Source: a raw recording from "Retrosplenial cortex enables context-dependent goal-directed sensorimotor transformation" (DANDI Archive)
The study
Thirsty head-fixed mice learn to lick for water within 1 s of a 3 ms single-whisker deflection, but only during one of two background noises, which alternate every 20 trials. Licking after a 10 ms tone is always rewarded. The authors ask how context changes cortical activity between sensation and movement.

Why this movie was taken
It is one of many sessions, not chosen for its content. Awake mouse PB176 (female, C57BL/6, P61; line inferred) carries jRGECO1a, brighter when neuronal population calcium rises. Widefield view of left dorsal cortex through the skull; no single cells. One dF/F panel, black -2.4%, white +8.5%, each pixel's 25th percentile subtracted. Anterior right, lateral up, midline at bottom; top right is outside the brain. 29.85 s, 200 frames, each averaging 15 raw frames at 100 Hz (0.15 s), so fast events blur. Blood volume and motion are uncorrected. Brown noise (whisker rewarded): whisker 2.9 s, first lick ~3.3 s, water; no-stimulus trial 12.9 s, no lick response; whisker 24.1 s, first lick ~24.7 s, water. Other movements unlisted. Approximate positions (x, y %): whisker S1 (36,42), whisker S2 (34,26), tongue/jaw S1 (61,41), tongue/jaw M1 (74,52), whisker M1/M2 (70,81), retrosplenial (43,90).

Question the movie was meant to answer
Does brightness change around whisker deflections, licks and the no-stimulus trial, where, and when?

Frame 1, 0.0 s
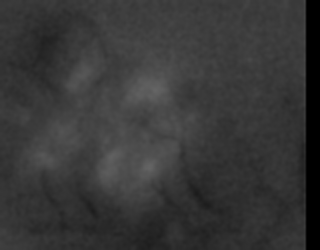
The left dorsal cortex of this awake mouse is in an uneven, low-activity state before the first whisker deflection. jRGECO1a reports calcium summed over many neurons, including their processes, so each patch reflects a local population rather than cells. Whisker input normally travels through brainstem and thalamus to whisker S1 and S2, which exchange signals with whisker motor cortex; tongue and jaw areas take part in licking and sense its movements. In this brown-noise block, a whisker deflection predicts water, so the experiment probes how a brief touch becomes a lick and how context gates that path.

Right now, populations medial and anterior to whisker S1, probably including limb and trunk somatosensory cortex, sit roughly 1–2% above their own low baseline, with weaker patches posteriorly, probably in visual cortex, and near the lateral sensory areas. Whisker S1 itself is not a distinct focus, and tongue/jaw M1, whisker motor and retrosplenial cortex are near baseline. This pattern is probably ongoing activity, perhaps tied to posture or small unlisted movements, but one frame cannot show whether it is rising or fading. The dark branching lines are surface vessels, and uncorrected blood volume could contribute to these small differences.

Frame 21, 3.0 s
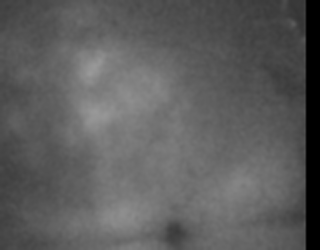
The touch has probably just reached the cortex. In the frame that starts 0.1 s after the whisker deflection, and before the first lick (~3.3 s), two compact populations near whisker S1 and S2 jump together to about 4%, from about 0.5% one frame earlier. Separate foci fit parallel thalamic input plus exchange between the two areas; in mice trained on a similar task, a single-whisker touch likewise evokes focal S1 and S2 responses (PMC8285666). Populations near whisker motor and retrosplenial cortex rise at the same time to about 3%, less sharply, within a broad increase, whereas tongue/jaw M1 has no distinct focus. The 0.15 s averaging hides which area led. Motor signal here could be spread from sensory cortex, whisking or preparation to lick.

Before the stimulus, activity waxed and waned without any listed trigger: lateral sensory cortex rose near 0.5 s, then a focus near tongue/jaw S1 at 1.1 s, with lulls near 1.5 and 2.5 s. A focus of nearly 3% just anterior to whisker S1 was already present at 2.85 s, in the frame that contains the deflection, so it may be ongoing face activity or the very first response. The broad part of the present rise could also be partly ongoing activity or arousal; the S1/S2 pair is the better evidence for touch. Vessels flip between dark and bright, so blood or motion contributes.

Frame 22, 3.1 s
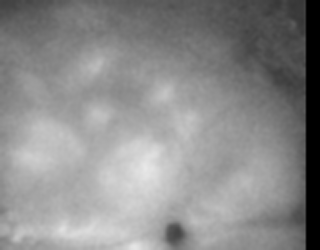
The response has spread from the touch-related pair to most of the dorsal cortex within 0.15 s, just before or around the first detected lick (~3.3 s). The populations near whisker S1 and S2 are still distinct and reach their own peak, a little over 5%, but the cortex around them has risen more, so they no longer dominate. The largest calcium signal is now in probable limb/trunk somatosensory cortex, at about 7%; probable visual cortex has gone from about 1% to nearly 6%, and posterior medial cortex is also high.

Two new small foci lie near tongue/jaw S1, perhaps face or forelimb territory, while tongue/jaw M1 is raised without a distinct focus, and whisker motor cortex has a broad increase. Prominent limb and visual areas suggest body movement or arousal as the mouse starts to respond, rather than touch alone spreading along the whisker pathway. Preparation to lick is also possible. Motion or blood could contribute, especially along the midline and to the broad part, but the separate patches favour a largely neuronal rise.

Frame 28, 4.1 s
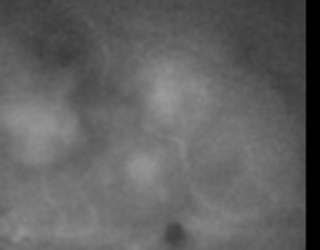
The cortex shifts from a brief touch response to a longer response around the first lick, which then fades. At about 3.3 s, the detected lick time, the population in probable limb/trunk somatosensory cortex peaks beyond the display's 8.5% limit, and the two foci flanking tongue/jaw S1 strengthen and then merge. Licking, jaw sensation and postural adjustment could drive these areas together. Tongue/jaw M1 shares a broad rise but still forms no clear focus.

Whisker S1 and S2 behave differently: their foci fade as neighbours peak, and by 3.5 s the cortex around whisker S1 is a relative low, near 3%. A short sensory volley, perhaps followed by local inhibition, would explain this; the frames cannot show inhibition directly.

By 4.1 s limb/trunk, orofacial and probable visual populations remain only modestly above their surroundings, the first two near 4%. The smooth fall probably combines declining firing with slow calcium and indicator decay; rising blood volume could deepen it.

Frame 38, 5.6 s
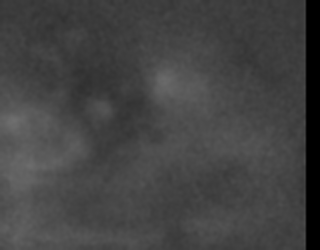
The cortex as a whole is returning toward its low baseline, but its areas do so at different rates. The probable limb/trunk population loses its distinct focus between 4.1 and 4.3 s, which fits firing there stopping after a brief movement. The orofacial population near tongue/jaw S1 outlasts it: it stands out more sharply at 4.3 s, falls and rises again, and is still about 2% at 5.6 s. Continued licking or swallowing of the water could keep sending it sensory input, though no licks are listed here.

Probable visual cortex dips, recovers to roughly 3% at 4.8 s, then fades, while low bands come and go medial to it. Local activity is therefore being renewed on a falling background, rather than everything decaying together. Blood volume may add to the slow decline.

A small focus near whisker S1 stands out at 5.3 s and persists weakly at 5.6 s without a listed deflection, perhaps from self-generated whisking or ongoing activity. Tongue/jaw M1 remains without a clear focus.

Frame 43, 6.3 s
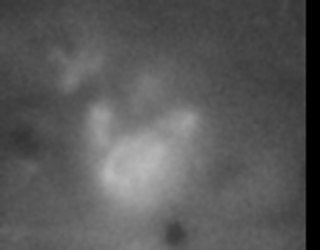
The somatosensory cortex becomes strongly active again with no listed stimulus, most likely because the mouse moves its body. The population in probable limb/trunk cortex is faintly raised by 5.8 s, then climbs steeply after 6.0 s, from near 2% to about 5% at 6.3 s. Two smaller populations rise with it, one near whisker S1 and one just medial to tongue/jaw S1, perhaps forelimb. A postural shift with whisking would drive these maps together through sensory feedback and motor-related input, though spontaneous activity could also do so.

Other areas change first: a posterolateral population, possibly auditory or association cortex, appears around 5.8 s, then weakens as activity shifts toward whisker S2. The orofacial patch fades while probable visual cortex falls to near baseline.

Whisker S1 activity therefore is not by itself a signature of the deflection, and strong limb activity does not require one. This local rise is too selective for a general blood or arousal signal alone. Tongue/jaw M1 still has no distinct focus.

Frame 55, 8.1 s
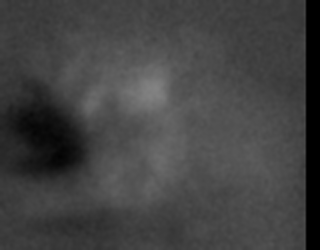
The mouse keeps its body-related somatosensory cortex active for more than a second, then that activity ends quickly while probable visual cortex falls unusually low. By 6.6 s the limb/trunk population joins the probable forelimb focus in one elongated zone. The zone weakens at 6.8 s, then its posterior end, perhaps hindlimb or trunk, climbs again to about 6% at 6.9 s and nearly 7% at 7.4 s, staying near 5% at 7.7 s. Repeated limb or postural movement could sustain this. The whisker S1 focus drops early from about 4% but lingers near 2–3% until 7.7 s, while a lateral population near whisker S2 grows to about 3.5%, so some whisking or exchange between these areas may accompany the body movement without being its main drive. From 7.7 to 8.1 s the zone drops to about 1.5%, as a population between whisker and tongue/jaw S1, perhaps nose or lip, rises to about 3%.

Probable visual cortex, slightly raised at 7.2–7.5 s, falls from about 1% to near −2% between 7.8 and 8.1 s. A shared pause in firing, from inhibition or lost excitatory drive, is plausible. The speed and confinement argue against slow blood-volume change alone, but the recording cannot separate these causes.

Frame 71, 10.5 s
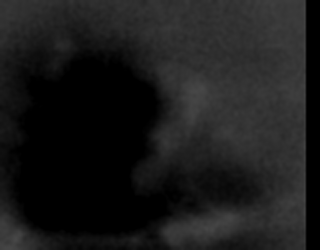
The posterior and medial cortex abruptly goes quiet, most likely in a shared pause in firing like the smaller visual-cortex one, which had largely recovered by 8.6 s. Before this, activity rose modestly across frontal and limb areas at 8.6–8.9 s, then faded to small foci by 10.1 s. The silence starts locally: a band of posterior medial cortex dips at 10.2 s and visual cortex nears the display's −2.4% floor by 10.35 s. Within the next 0.15 s, whisker S1, whisker S2, the posterior part of probable limb/trunk cortex, visual and retrosplenial cortex all fall below that floor, hiding the true depth.

Tongue/jaw S1 and M1 are still near baseline, while a separate low appears near whisker motor cortex. Loss of shared excitatory drive spreading through connected areas could explain this pattern. In other recordings, cortex alternates between active and silent "down" states in quiet wakefulness and arousal abolishes the silent ones (PMC8417369), but arousal was not measured here. No stimulus or lick is listed.

The speed argues against blood volume alone, though midline brightening from 8.6 s, with vessels standing out, suggests blood or motion also contributes.

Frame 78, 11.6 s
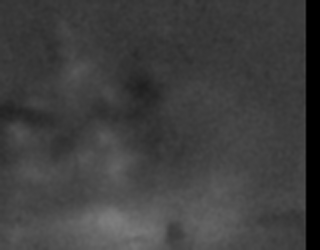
The widespread pause ends area by area, as expected if a silent state moves across cortex and local networks restart separately. Within 0.15 s, retrosplenial and medial cortex rise from below the display floor to roughly 1–2%, while tongue/jaw S1 and M1 fall from near baseline to almost −2%. The silence therefore reaches the orofacial areas about 0.15 s late rather than sparing them.

A population just anterior to whisker S1, extending forward into probable nose or lip cortex, then rises to a little over 2% at 10.8 s without a listed deflection, and is gone by 11.1 s; anterior frontal cortex follows with a broad rise near 1.7% at 10.95 s. Rebound firing as thalamocortical and local excitation resumes is plausible; self-generated whisking or face movement could also do this. Probable visual cortex stays below the floor longest, partly recovers, then drops again as a small patch at 11.3 s.

By 11.6 s most cortex is near baseline, with a retrosplenial focus near 2.5%. Such rapid, local reversals argue for changing neuronal activity rather than blood volume alone, though midline vessels may add to the retrosplenial signal.

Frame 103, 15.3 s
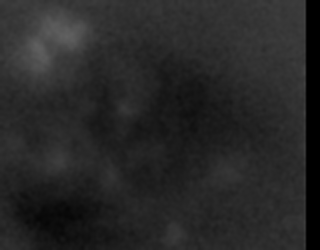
The cortex shows no response in the no-stimulus trial at 12.9 s; instead, strong local lows move from area to area. From 12.9 to 13.5 s the sites near whisker S1 and S2 that answered the first touch stay within about 1% of baseline, and mean activity does not rise as it did after the deflection. That fits a trial with neither touch nor a lick response, although one trial averaged in 0.15 s frames cannot exclude a very brief or small signal.

The retrosplenial focus is gone by 12.2 s. Posterior medial cortex drops to the display floor at 12.5 s, then probable visual cortex from 12.6 to 13.2 s, spanning the trial. A low in probable nose or lip cortex appears at 12.8 s, lifts by 13.05 s and returns deeper at 13.2 s, reaching tongue/jaw S1, just as visual cortex recovers. The widespread pause has thus given way to local ones; shifting thalamocortical drive or local inhibition could produce them.

Modest activity returns posteriorly, with visual cortex reaching about 1.7% at 14.7 s. Orofacial cortex then falls to the floor again at 15.0–15.2 s, together with posterior medial cortex, before a posterolateral, possibly auditory, pair reaches about 1.6% at 15.3 s. None of these has a listed trigger.

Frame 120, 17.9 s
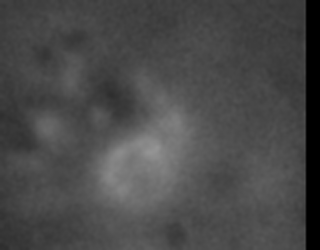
The somatosensory cortex shifts from scattered, alternating activity to a stronger rise in body areas, most likely because the mouse moves again. After the posterolateral pair fades by 16.2 s, lateral visual cortex drops near the display floor for at least 0.3 s, then largely recovers. A probable nose or lip population activates first, at 16.7–16.8 s; by 17.0 s it is joined by populations near whisker S1, tongue/jaw S1 and probable forelimb cortex, all at about 2%, so the activity spreads outward through the face map. Within 0.3 s the nose or lip site has swung to about −1.6%, and by 17.4 s tongue/jaw S1 is near −1.5%. Local inhibition or a shared pause after a brief excitatory burst could explain such reversals.

By 17.9 s, the probable limb/trunk population reaches nearly 4%, higher around its edge than at its centre and continuous with forelimb cortex, while whisker S1 remains a relative low. That favours limb or postural feedback over whisking, although spontaneous activity is possible. A separate visual focus and a roughly 1% rise across most cortex suggest added arousal; blood or motion could contribute to the broad part. No stimulus or lick is listed.

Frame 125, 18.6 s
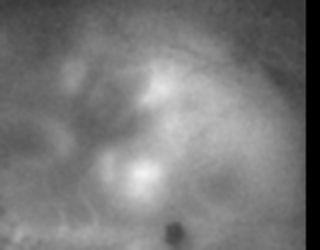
The mouse probably makes a stronger body and face movement, engaging somatosensory and frontal motor cortex together without a listed stimulus or lick. The first limb/trunk rise does not simply grow: it slackens at 18.0 s while activity extends through probable forelimb cortex into the nose or lip area, forming a crescent of about 3% by 18.15 s. A milder frontal increase, near 2%, begins in the same frame. After 18.3 s, compact populations in probable hindlimb/trunk and nose or lip cortex climb steeply, reaching about 8% and 7% by 18.6 s. A broad frontal rise reaches about 5% around tongue/jaw M1, still without a sharp focus there.

Because sensory and frontal areas rise in the same frames, the recording shows no frontal lead; motor command, sensory feedback and arousal could all be arriving together within 0.15 s. Whisker S1 stays near baseline until 18.3 s, then rises to only about 2.5%, so whisking is an unlikely main drive; local inhibition is possible. Midline vessels brighten from 18.1 s, so blood or motion may inflate the broad rise, but not easily the separate foci.

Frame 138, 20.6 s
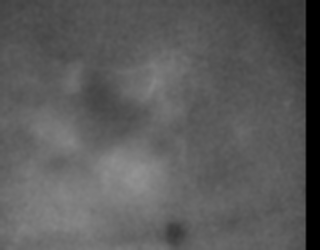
The movement-related state moves backward through cortex: frontal motor activity falls while body sensory areas stay active and visual cortex joins late. Tongue/jaw M1 and its surroundings drop from about 5% to 2–3% by 19.2 s, as the nose or lip focus fades. Within probable limb/trunk cortex, the peak shifts to a smaller posterior population at 18.9 s, then both parts merge with forelimb cortex at 7–8%. Successive hindlimb, trunk and forelimb movements could produce this, with feedback outlasting the motor drive.

Probable visual cortex starts low at 18.9 s and reaches 6–7% by 19.4 s. Activity then slackens everywhere at 19.8 s and surges again by 20.1 s, when trunk cortex reaches about 8%, anterior visual cortex about 7% and even whisker S1 4–5%; a second bout of movement could do this. In voltage imaging of running mice, limb cortex depolarises, primary visual cortex does so transiently and barrel cortex hyperpolarises (PMC5883328), which fits the low whisker S1 before this surge, though running was not measured here. A posterolateral, possibly auditory, population stays near 1% throughout, so the drive is selective. Between 20.3 and 20.6 s activity falls across most areas, leaving limb/trunk near 3–4%, probably because movement ends or pauses.

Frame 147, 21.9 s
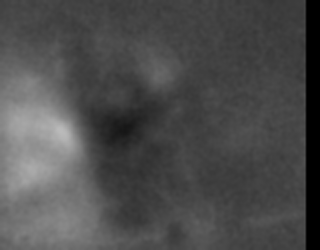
Somatosensory and visual cortex part company: the body map stops abruptly while probable visual cortex stays active. First, somatosensory activity renews. At 20.9 s the limb/trunk population climbs back to about 5%, and by 21.0–21.3 s a lateral band from the edge of whisker S1 into probable nose or lip cortex is active with it near 4%, so movement has probably resumed after a short pause. Retrosplenial and posterior medial cortex dip to about baseline at 21.0 s, then recover. Visual populations grow from 21.0 s and peak near 6.4% at 21.6 s.

A relative low at the posterior edge of whisker S1, present from 21.0 s, deepens to about 0.4% by 21.75 s. By 21.9 s limb/trunk cortex falls to about 0%, with a minimum near −1.4% just medial to whisker S1; frontal cortex drops too. Visual cortex remains near 5%, behind a sharp border. Separate thalamic inputs could allow this, with movement feedback ceasing or inhibition silencing body areas while visual drive or arousal persists. Such speed and selectivity argue against blood alone, though a bright vessel streak along the frontal midline at 21.0–21.3 s suggests blood or motion. No stimulus or lick is listed.

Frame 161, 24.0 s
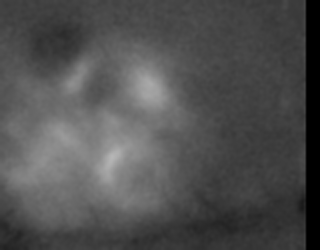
The somatosensory cortex is active again before the second deflection, so the touch at 24.1 s will arrive on a different background from the first. The pause in the body map spreads first: by 22.6 s a low near −1.5% covers whisker S1 and neighbouring face cortex, while probable visual cortex falls from about 5% to 2%, briefly partly recovers, and nearly fades by 23.3 s. Loss of excitatory drive or local inhibition could explain this.

Recovery begins medially but not steadily. A weak strip beside whisker S1, probably forelimb cortex, precedes a limb/trunk focus above 2% at 23.3 s, which fades by 23.6 s as probable nose or lip cortex starts to rise. From 23.7 s, a narrow strip at the posterior edge of limb/trunk cortex, the nose or lip population, visual cortex and a narrow strip just posterior to whisker S2 rise together, reaching about 3–5% by 24.0 s. More posterolateral, possibly auditory, cortex stays slightly below baseline. Their earlier start rules out the deflection as the initial trigger; movement or spontaneous reactivation is likelier. Whisker S1 rises only broadly, to about 2%, and whisker S2 itself has no clear focus. Frontal cortex, including tongue/jaw M1, stays near baseline, so no preparatory rise before licking is evident.

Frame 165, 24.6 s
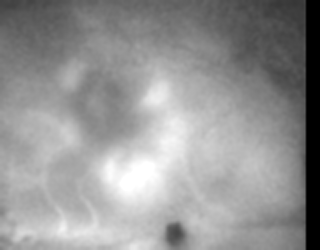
The second touch is followed by a faint response, then a cortex-wide rise before the detected lick (~24.7 s). By 24.3 s the earlier limb/trunk and nose or lip activity has fallen to about 3%. The population near whisker S2 rises from about 2% to 3% as the earlier strip beside it shifts forward onto that site, and a weak rise to nearly 2% appears near whisker M1/M2, which had been at baseline. The whisker S1 site that answered the first touch hardly changes, staying near 2.5–3%, and the sharper focus behind it, at the edge of visual cortex, was already active. Touch could drive S2 and motor cortex through thalamocortical and corticocortical pathways, but without a clear S1 step the evidence is weak. Already active or suppressed circuits may have blunted it.

At 24.4 s calcium jumps everywhere within one frame: frontal cortex, including tongue/jaw M1, reaches about 4% while limb/trunk and nose or lip cortex reach about 5%, so no area clearly leads. Lick preparation, early movement and arousal could all contribute. By 24.6 s limb/trunk cortex exceeds the display's 8.5% limit, joined by forelimb and nose or lip populations, probably as body and face move. Whisker S1 stays a relative low, as in the first trial. Vessels and a sharp midline dark spot appear at 24.4 s, so motion or blood may inflate the broad rise.

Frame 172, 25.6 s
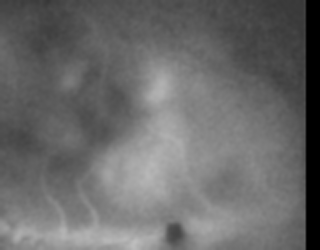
The orofacial cortex engages briefly just after the detected lick (~24.7 s), while the body map stays active longer. At 24.9 s activity spreads from the probable nose or lip focus into tongue/jaw S1, which reaches about 8%, and a fainter patch stands out near tongue/jaw M1, its first local focus in this recording. Tongue contact and jaw movement would drive the sensory area, with motor output or S1 input probably recruiting M1. Both foci have gone by 25.2 s, though the nose or lip population stays high until 25.4 s.

A posterolateral strip, possibly auditory cortex, strengthens at 24.8–24.9 s; lick or water-delivery sounds could contribute. Limb/trunk cortex stays at or near the display limit from 24.6 to 25.4 s, waxing and waning mainly in extent, and spreads to merge with forelimb cortex at 25.4 s. This suggests sustained or repeated body movement, before it falls to about 5% by 25.6 s. Whisker S1 remains low and probable visual cortex falls to about 1–2%, so posterior areas quiet sooner than body and frontal areas.

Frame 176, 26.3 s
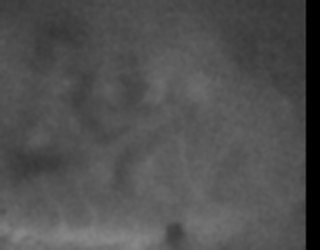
The movement-related state around the second lick winds down, and most of the cortex returns toward baseline within about 0.5 s. Limb/trunk cortex falls from about 5% at 25.6 s to below 2% at 26.3 s, while the frontal rise, including tongue/jaw M1, declines alongside it. The probable nose or lip population fades more slowly and is still a small focus near 2%, with a weaker one close to tongue/jaw S1. Continued licking or swallowing could sustain these populations, although lingering calcium from their earlier firing might too. The fairly smooth fall fits firing ceasing as movement ends, followed by calcium and indicator decay.

Probable visual cortex goes further: a compact low deepens to about −1% by 26.1 s, then partly recovers, which suggests a local pause rather than decay alone. At 26.3 s, a narrow low also forms along the posterior edge of limb/trunk cortex. Whisker S1 loses its contrast mainly because its neighbours fall to its level, not because it is reactivated.

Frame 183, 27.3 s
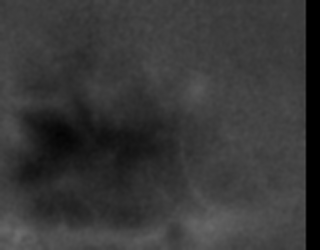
The visual cortex activates briefly and is then caught in another widespread pause, like the one near 10.5 s. By 26.4 s a population in probable lateral visual cortex rises. By 26.7 s the activity fills a sharply bordered territory, with a small focus near 4–5%, while a weaker limb/trunk focus comes and goes. Shared visual thalamic input or local recurrent excitation could produce this; no stimulus or lick is listed.

The pause starts elsewhere. A low medial to whisker S1 extends along its posterior border by 27.0 s, then spreads into limb/trunk and posterior medial cortex by 27.2 s as a weak patch rises to about 2% near whisker S1/S2. Within another 0.15 s visual cortex falls from about 1% to near −2% and that patch fades. Frontal cortex stays near baseline and a tongue/jaw S1 focus persists near 1%. This sequence suggests silence spreading between connected areas, probably through lost excitatory drive; such a fast, patterned fall argues against blood volume alone.

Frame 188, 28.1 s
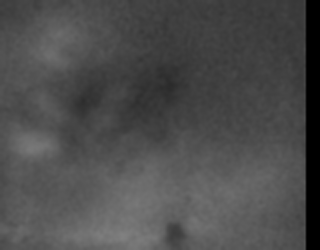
The second widespread pause ends as the first did, with silence shifting across cortex while local networks restart at different times. At 27.4 s posterior medial and parts of probable visual cortex are already recovering, but the low reaches laterally into whisker S1, and limb/trunk cortex stays low. Within another 0.15 s a compact population at the posterior edge of whisker S1, close to the site that answered the first touch, jumps to almost 3%. It loses its sharp outline by 27.8 s, lingers near 2% at 27.9 s and is gone by 28.1 s. A posterolateral, possibly auditory, pair appears with it near 2%. Rebound excitation could produce this, as suspected at 10.8 s; whisking could too, but no deflection is listed.

A brief low appears in posterior medial cortex at 27.8 s, while a posterior visual focus grows to about 3.5% by 27.9 s and outlasts the whisker one. By 28.1 s medial cortex, from limb/trunk to whisker M1/M2, rises broadly to about 2%, while cortex around whisker S1 and toward the face area dips. Early movement or arousal is possible, but the sharper midline dark spot warns that blood or motion may contribute.

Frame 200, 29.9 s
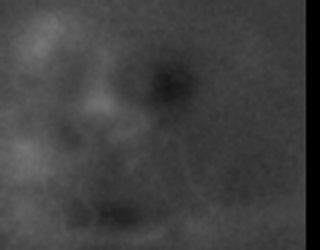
The somatosensory cortex runs a brief burst without any listed stimulus or lick, then falls into another local pause. The broad medial rise at 28.1 s does not build into a cortex-wide response. Instead it sharpens into probable limb/trunk and forelimb cortex, peaking near 4% at 28.2 s, with a small focus near whisker S1 that reaches almost 3% at 28.4 s. By 28.7 s limb/trunk has faded and activity has moved laterally to populations around whisker S1 and probable nose or lip cortex, while the forelimb focus persists to 28.9 s. A small movement or self-generated whisking could drive this, as could spontaneous recurrent excitation.

By 29.3 s limb/trunk cortex becomes a low, and by 29.6 s the silence deepens in tongue/jaw S1 and nose or lip cortex, to about −1.3%, and reaches posterior medial cortex. By 29.9 s the orofacial low has contracted to the nose or lip area. Visual, posterolateral and, at 29.9 s, whisker S1 populations are active near 2–2.5% beside these lows. Frontal areas, including tongue/jaw M1, stay near baseline. Selective loss of drive or local inhibition fits better than a global blood change, so the recording ends with strong ongoing activity that can resemble touch locally.

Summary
In this awake mouse, jRGECO1a reports calcium summed over many neurons. Whisker touch reaches S1 and S2 through brainstem and thalamus; their links with motor cortex can help turn touch into licking.

After the 2.9 s deflection, paired populations near S1 and S2 rose from about 0.5% to 4% by 3.0 s. Activity then spread across most cortex, and limb/trunk cortex exceeded 8.5% around the first lick (~3.3 s). The second touch (24.1 s) met already active cortex. Its sensory response was faint, with no clear S1 step, but a cortex-wide rise followed at 24.4 s, strong limb/trunk activity at 24.6 s, and tongue/jaw S1 activity with a faint M1 patch at 24.9 s.

Between trials, body areas activated without listed triggers at 6–7.7 s and 18–21.6 s, probably with movement. Widespread pauses near 10.5 and 27.3 s ended area by area, and smaller local lows filled 12–15 s. The last frames show ongoing local activity beside silent patches.

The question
The movie answers this partly. Brightness rose after both deflections: near S1 and S2 at 3.0 s, then cortex-wide by 3.1 s; weakly near S2 and whisker M1/M2 at 24.3 s, then cortex-wide from 24.4 s, with no area clearly leading. Both broad rises began before the detected licks. Lick-time activity was strongest in limb/trunk cortex (3.3, 24.6 s), with tongue/jaw S1 clear at 24.9 s. The no-stimulus trial (12.9–13.5 s) showed no S1/S2 pair and no broad rise, only local lows. In another mouse of the dataset, a deflection without a lick gave a 1–1.5% rise near S1 and S2 and no cortex-wide rise, which links the broad rise more to responding than to touch.

Unlisted events near 8% (18.6–20.1 s), 0.15 s averaging and uncorrected blood or motion prevent separating touch, lick preparation and movement. In a calcium-insensitive control mouse, the whole field shifted by about 1% between frames and vessels brightened, without compact patches like these. Two rewarded trials in one context cannot test context.

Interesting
1. Widespread pauses (10.5, 27.3 s) shifted between areas and were followed by brief activity beside whisker S1 (10.8, ~27.6 s). They could be down states with rebound firing in quiet wakefulness. The pattern is clear; the cause is uncertain. Multi-site electrophysiology with pupil and face video, plus a blood-volume-corrected signal, would test this.

2. Whisker S1 became a relative low while neighbouring body areas were highly active (3.5, 17.9, 24.6 s), though not in the surge at 20.1 s. In running mice, limb cortex depolarises while barrel cortex hyperpolarises (PMC5883328), so movement-related inhibition or weaker drive could explain this. I am fairly sure of the contrast, but not that S1 firing was suppressed. S1 recordings from identified interneurons, with whisker and body tracking, would distinguish these.

3. The first touch followed a lull and gave a clear S1/S2 pair; the second arrived during ongoing activity and gave a weaker one, yet licking followed both. In other mice, ongoing fluctuations account for much of the variability of sensory responses (PMC6510533). But in another session of this mouse, a touch after a similar lull raised the same sites to only about 1.7% at first, so a quiet background is not sufficient. Confidence is low. Sorting many trials by pre-stimulus activity, or triggering deflections on it, would test this.

